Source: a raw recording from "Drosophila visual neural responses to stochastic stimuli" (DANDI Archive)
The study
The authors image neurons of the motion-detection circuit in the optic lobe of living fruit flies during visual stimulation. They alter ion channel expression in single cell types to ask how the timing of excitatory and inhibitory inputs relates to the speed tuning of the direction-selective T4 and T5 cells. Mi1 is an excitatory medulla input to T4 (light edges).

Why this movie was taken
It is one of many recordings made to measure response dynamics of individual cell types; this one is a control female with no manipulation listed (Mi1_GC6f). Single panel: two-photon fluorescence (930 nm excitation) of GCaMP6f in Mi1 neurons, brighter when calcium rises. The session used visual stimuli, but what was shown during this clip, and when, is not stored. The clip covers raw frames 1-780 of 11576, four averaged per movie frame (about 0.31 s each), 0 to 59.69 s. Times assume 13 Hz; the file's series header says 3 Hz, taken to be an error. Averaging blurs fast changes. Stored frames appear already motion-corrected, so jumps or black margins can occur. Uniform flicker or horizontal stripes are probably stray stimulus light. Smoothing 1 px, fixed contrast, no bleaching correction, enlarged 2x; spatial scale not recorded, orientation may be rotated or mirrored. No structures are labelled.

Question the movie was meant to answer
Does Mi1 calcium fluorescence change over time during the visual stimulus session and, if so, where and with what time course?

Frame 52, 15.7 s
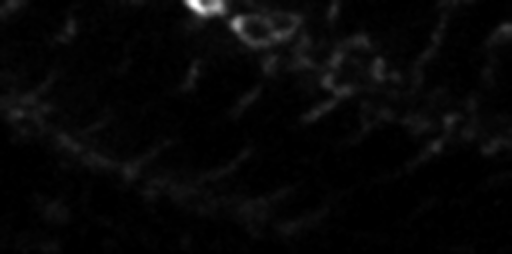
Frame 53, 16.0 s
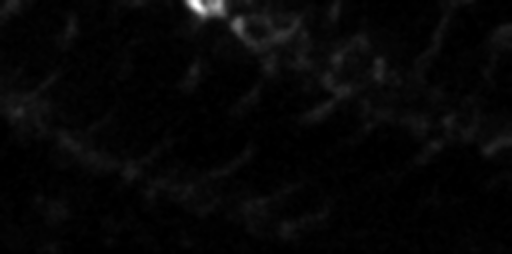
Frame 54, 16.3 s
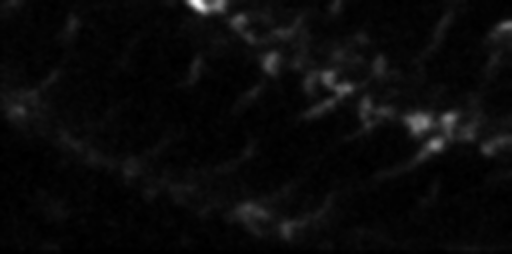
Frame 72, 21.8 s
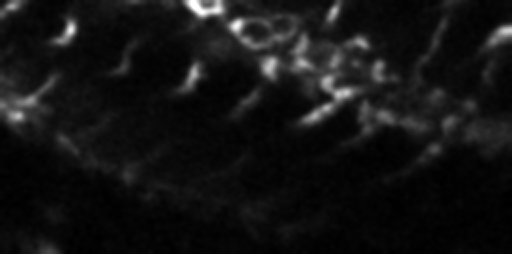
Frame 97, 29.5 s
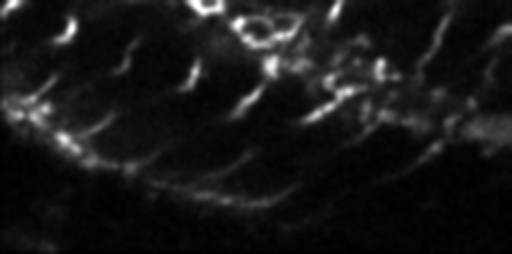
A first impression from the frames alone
A lasting calcium rise advances across neighbouring Mi1 columns over about 25 s, in both layers. Seen: the outermost band terminals brighten by 16.9-20 s, the next cluster and its neurite by 25.5 s, the next swellings by 30.5-33.8 s, the hanging terminal by 34.8 s, the swelling beneath it by 35.7-37.2 s and the process beyond the inner end by 39-50 s. In the distal zone the edge profile is high by 13.5-15 s and the farthest arbors only at 35-44 s. Most reached compartments stay elevated for many seconds. Established: Mi1 columns are retinotopic, so this order could follow a slowly moving luminance border. Inference: a slow front of extracellular potassium, glial or neuromodulatory origin, or an oblique drift of the tissue through the focal plane, would also give an ordered advance. The background predicts none of these.

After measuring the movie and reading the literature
Lasting calcium rise creeps across fly Mi1 neurons
In one recording of one control fly, calcium in visual Mi1 neurons rose about ten-fold and stayed high for at least 14 seconds at all 34 measured spots, mostly reaching one part of the tissue after another over about 25-30 seconds; the cause is unknown, and five other clips did not show it.

The tests that would settle the cause cannot be run: there is no stimulus log, structural marker, z-stack or dark control, and the rest of the recording is not available. The source paper could not be opened. What follows is one event in one fly.

Mi1 cells are graded, retinotopic columnar neurons that normally brighten briefly to light (established). In the first 12 s both layers pulse together and fall back. From about 13 s calcium rises and stays up: 34 of 34 spots remain above half of their rise for at least 14 s, at 4.5-17.6 times baseline; 19 of 34 are still above half at the end.

The order is real but imperfect. In consecutive bins, chosen without regard to brightness, half-rise follows position (22 band bins, rho 0.74-0.93; 21 distal bins, 0.80-0.87), above every circular shift. My first perfect ordering in the band omitted two spots on a thin process that rises early; with all nine, rho is 0.75, 0.75 and 0.94. The distal zone has an early island and late arbors, and upper neurite segments lead lower ones. 'Both layers in parallel' and 'column by column' are therefore not established.

At 13 of 20 spots with usable early pulses, the pulses vanished before the rise; at 7 they did not. In one control with similar pulse spacing, 0 of 49 tiles lost them. The stimulus sequence may still differ.

Could processing make this? Averaging four raw frames blurs about 0.31 s and cannot create a 25-s order; contrast is fixed; clipping is rare; bleaching has the wrong sign. A single plane may hide which parts belong to one cell. The excerpt starts at raw frame 1, so a session-start effect is possible, and it ends before recovery. Focal drift is unlikely overall, as 28 of 29 tiles keep their shape, but it may contribute on the right, where shape correlation is 0.58-0.77.

None of five siblings shows it, though none covers a session start. A disturbance of tissue, circuit or eye seems likelier than the display (about 0.6), an inference. Some steps coincide with the pulse clock, but onsets as a set do not. Locust spreading depolarization moves at about 1.8 mm/min, over ten-fold faster if column spacing is as assumed; fly-brain propagation was not measured in the nearest paper opened. What is left as new is the ordered, lasting Mi1 rise itself; its mechanism is untested.

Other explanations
1. Stimulus-driven, slow border or a change of stimulus epoch (about 0.25). For: Mi1 is retinotopic (established); a sustained epoch exists in another control; some steps fall on the pulse clock. Against: onsets as a set are not clock-locked (R 0.04), the rise is staggered by about 25-30 s, and there are islands out of order. A stimulus log would decide.
2. Oblique focal drift (about 0.1 as main cause; plausible contributor on the right). For: small shift at 20-27 s, right-band shape change. Against: 28 of 29 tiles keep their shape, left band 0.91-0.94 through an 11-14-fold rise.
3. Spreading depolarization. For: known in insects, with loss of function. Against: with an assumed column spacing (6-10 um; no scale stored) the advance is about 0.1 mm/min, over ten-fold below the locust estimate of 1.8 mm/min; pulse loss, where seen, comes first; the same fly responds in its other clip.
4. Preparation: heating or damage by the laser, bath creeping over the eye, seizure-like drive. For: first minute of the recording. Against: no direct evidence either way.

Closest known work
Nearest opened: PMC3236231 (passages), potassium surges in the Drosophila brain under ouabain or anoxia. Same: fly brain, ionic failure as a candidate. Differs: imposed stress, electrode; propagation could not be measured because of brain size. PMC5579280 (passages): locust chill-induced spreading depolarization, about 1.8 mm/min. Same: advancing neuropil event. Differs: species, chilling, speed, no calcium imaging. PMC6823504 (passages): Mi1 two-photon imaging at about 13 Hz with a ~10 min full-field stochastic stimulus; voltage and glutamate indicators; no slow wave in the passages seen. PMC5550430 (not opened; abstract): spreading seizures in mouse visual cortex, larger than visual responses. Left as new: an ordered, lasting calcium rise across one fly's Mi1 cells, one event, cause unknown. The search was small (10 searches).

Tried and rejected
Step-locking to the 4-s clock: suggested by the kymograph, rejected for 31 spots (R 0.04). Perfect band order (rho 1.0): withdrawn after restoring the two omitted spots. General loss of pulses before the rise: narrowed to 13 of 20 spots. A common fast rhythm after 36 s: periods near 1.8 s in several spots but mean pairwise correlation 0.23, so not interpreted. Normalised sharpness as a focus measure: falls as signal rises, confounded by noise. Pairing distal and proximal parts of a cell: neurites leave the plane. Bleaching: wrong sign.

